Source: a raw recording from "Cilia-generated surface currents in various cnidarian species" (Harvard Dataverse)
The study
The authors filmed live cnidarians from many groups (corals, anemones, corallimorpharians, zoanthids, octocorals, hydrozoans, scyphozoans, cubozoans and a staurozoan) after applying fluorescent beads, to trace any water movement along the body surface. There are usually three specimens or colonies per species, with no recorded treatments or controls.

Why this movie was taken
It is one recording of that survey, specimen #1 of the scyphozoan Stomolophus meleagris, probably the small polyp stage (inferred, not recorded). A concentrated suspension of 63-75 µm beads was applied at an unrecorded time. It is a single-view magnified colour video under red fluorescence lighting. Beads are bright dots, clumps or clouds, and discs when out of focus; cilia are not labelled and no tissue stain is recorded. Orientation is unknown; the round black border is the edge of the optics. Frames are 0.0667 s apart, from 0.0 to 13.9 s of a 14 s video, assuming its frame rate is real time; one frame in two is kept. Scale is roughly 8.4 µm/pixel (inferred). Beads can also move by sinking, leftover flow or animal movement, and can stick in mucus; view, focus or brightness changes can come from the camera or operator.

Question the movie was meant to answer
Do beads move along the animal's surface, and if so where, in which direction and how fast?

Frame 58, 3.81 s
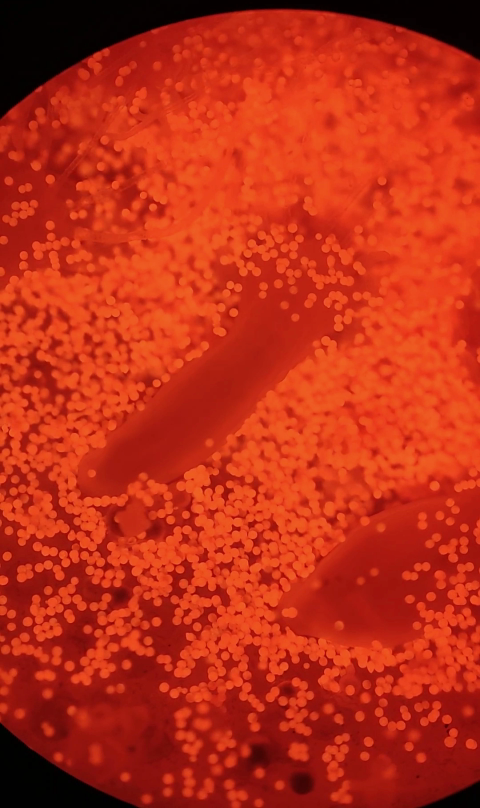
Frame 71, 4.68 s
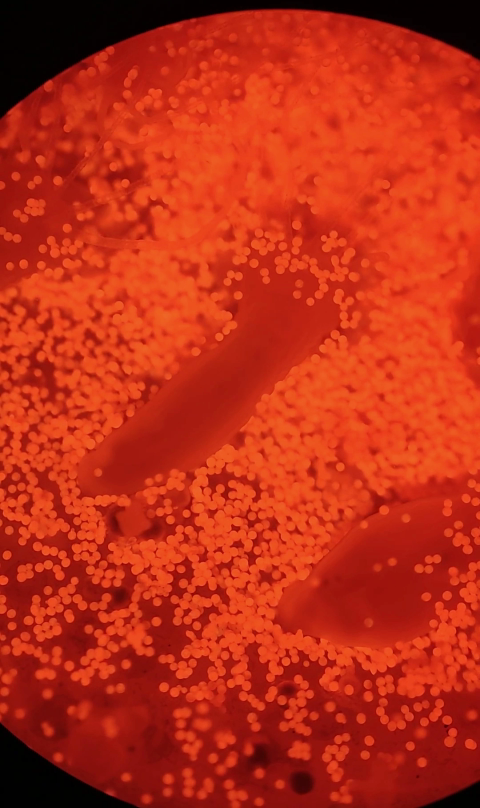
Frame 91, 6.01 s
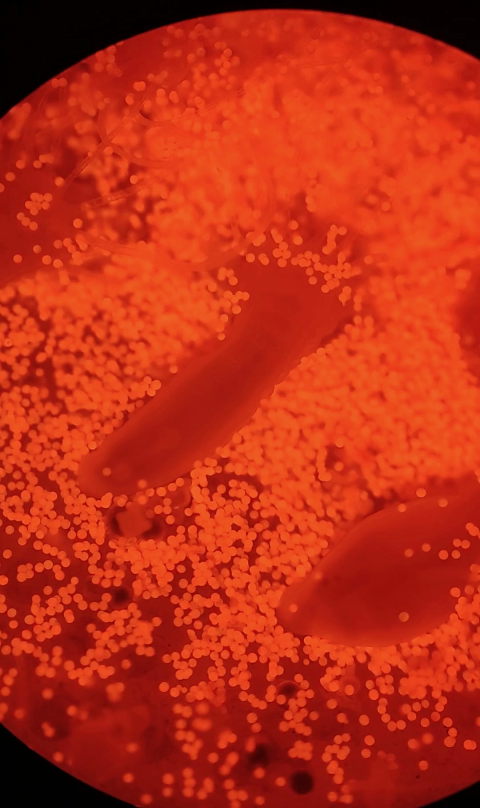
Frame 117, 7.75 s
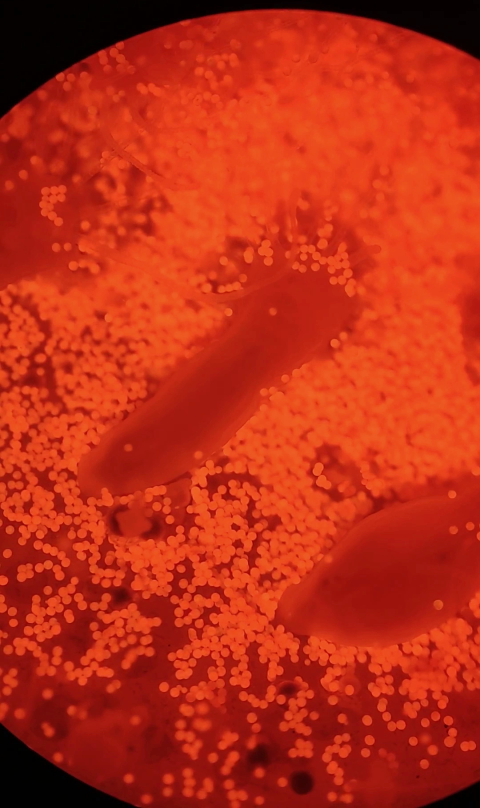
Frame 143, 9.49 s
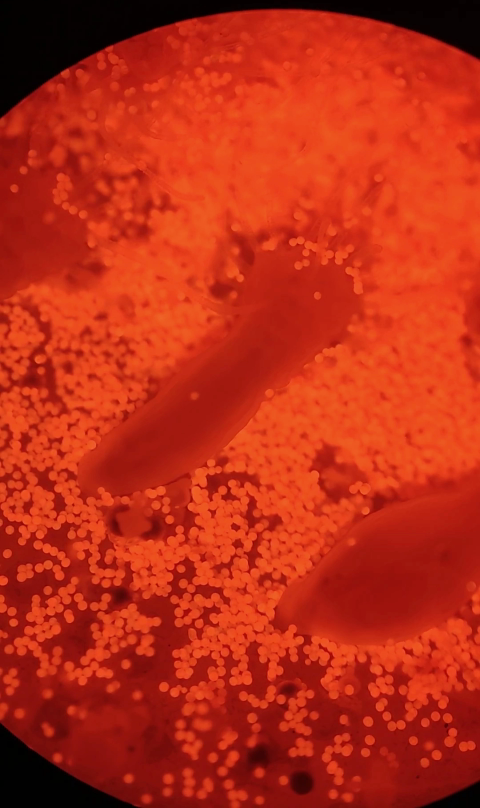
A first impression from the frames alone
Beads repeatedly cross the basal tip obliquely, faster than a neighbouring bead on the same base. Seen: single beads appear at the lower edge of the tip and move up across it toward the upper rim at about 3.5-3.9 s, 5.6-6.4 s, 6.8-7.5 s and 9.9-10.7 s, apparently along nearly the same path. Estimated speed is 0.2-0.4 mm/s, largely across the body axis, while a bead a few bead-widths away on the upper rim was creeping below 0.1 mm/s. This conflicts with a simple picture of uniformly weak drive at the base. Inference: the base may draw settled beads off the surrounding pile, with flow that curves or spirals round the foot before joining the lengthwise stream. Cilia with a tilted beat, or water feeding in from below, could do this. Bead identity between sampled frames is assumed.

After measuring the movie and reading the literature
Beads cross a jellyfish polyp's foot obliquely
On one small jellyfish polyp, beads leave the pile at the lower edge of its narrow foot and move across the foot at a steep angle to the body before turning mouthward or stalling, which is more likely how the known foot-to-mouth stream begins on a rounded foot than a spiral.

What could not be tested comes first. Whether cilia wind water round the foot needs a second view or a bead followed round the far side; neither exists here. The repeats probably come from one individual.

Stomolophus polyps are ciliated and, according to the dataset's paper, drive water from foot to mouth (PMC13111671). The first reader noticed beads crossing the base of the lower polyp. That is correct: 4 of 4 cited passages are continuous bead movements at 0.25-0.35 mm/s and 70-91 degrees to image-right. After the first 3 s, 10 of 16 tracks on the tip are steep and the other 6 are at 31-45 degrees, against 46 of 47 near-axial tracks on the same body. Tissue and substrate are still. The slow neighbour is real but temporary: 0.02-0.11 mm/s during the earlier cited crossings, then 0.25-0.28 mm/s along the body.

The steep lane recurs in imaris_3 (6 of 10 tip tracks) and rfp_3 (1 of 2). Matching spots suggest these show the same polyp. The main movie's upper polyp has none (0 of 6), so I claim it for one polyp only.

The pattern looks like the start of an ordinary stream fanning over a rounded, tilted foot. From the same lower edge another lane runs mouthward along the lower outline, and some crossed beads continue mouthward along the upper rim while others stall. The single projection matters: a foot tilted toward or away from the camera could make a lengthwise path look transverse. Cutting the movie into excerpts or averaging could not make the paths, which are followed frame by frame; dense piles can break or merge tracks, so counts are approximate.

A counter-moving dim bead on the imaris tip first seemed to show far-side return. Checking weakened this: dim beads over the body drift the same way, and several sharpen, stop and are carried back mouthward. They look like beads coming down through water in front of the animal. That drift is opposite to the crossings, so sinking does not explain the crossings. A faint disc on the upper polyp and tip tracks slightly past perpendicular remain unexplained, leaving about 12% for a circumferential current.

The nearest paper is the source itself, which describes longitudinal flow; the passages I read mention no lane like this, and its figure was unavailable. This is a modest local detail of a known current.

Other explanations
(a) True azimuthal or spiral transport (tilted beat): about 12%, lowered. It needs a bead followed round the far side; none was. The apparent far-side evidence weakened when checked: a dim, blurred bead crosses the imaris tip the opposite way (f111-156, -119 deg), but dim beads over the body drift in nearly the same direction (-108 and -112 deg), and several sharpen, stop and are then carried back mouthward. They look like beads sinking or drawn inward through the water in FRONT of the polyp until its surface stream catches them, not like far-side return. Still unexplained: the upper polyp's faint disc, f68-112, and the tip bead that ends in the lower-edge row.

(b) Outer inflow or recirculation contributing to the oblique lane: about 15%, compatible with the main explanation. A bead in rfp_3 drifts in from open water before crossing.

(c) Sinking, rolling or leftover application flow: about 5%. Against: crossings go opposite to the drift of the blurred beads, recur to 10.7 s, and nearby bed beads are still. Leftover flow may affect the crossings before about 2-3 s, which are not relied on.

(d) Polyp or stage motion, or different beads popping into view: under 3%.

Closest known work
PMC13111671 (opened, passages; source paper): nearest. Same species, assay and foot-to-mouth stream. Left as new: the steep lane and its fan-like start at the foot of one polyp.
PMC13319206 (opened, passages): black-coral ciliary vortices shaped by polyp form; a different group, and near the mouth.
PMC7200650 (not opened, abstract only): coral ciliary vortices in general.
PMC9992524 (not opened, abstract only): Cassiopea suction pumping, by pulsing rather than cilia.
Searches in checks found nothing on flow at the scyphopolyp foot.

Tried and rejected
First looked at the upper polyp's tip: not the one meant, no crossing. Rejected stage or tissue motion and bead popping. Far-side counter-flow: first taken as evidence for rotation, then largely rejected after checks. No such disc was found at the main movie's lower tip in sampled frames, although the same montage method shows it on the upper polyp. Counts against the reading: 6 of 16 main, 1 of 2 rfp_3 and 4 of 10 imaris tip tracks are not steep; 0 of 6 in the upper polyp; 7 of 41 imaris body tracks are not axial (3 of them pointing down or baseward; a rerun with slightly different detection listed 5 such tracks). A check and the rfp2 panel of a check used the wrong folder (the strobila rfp_2) and are discarded; rfp_3 was re-measured correctly in a check.

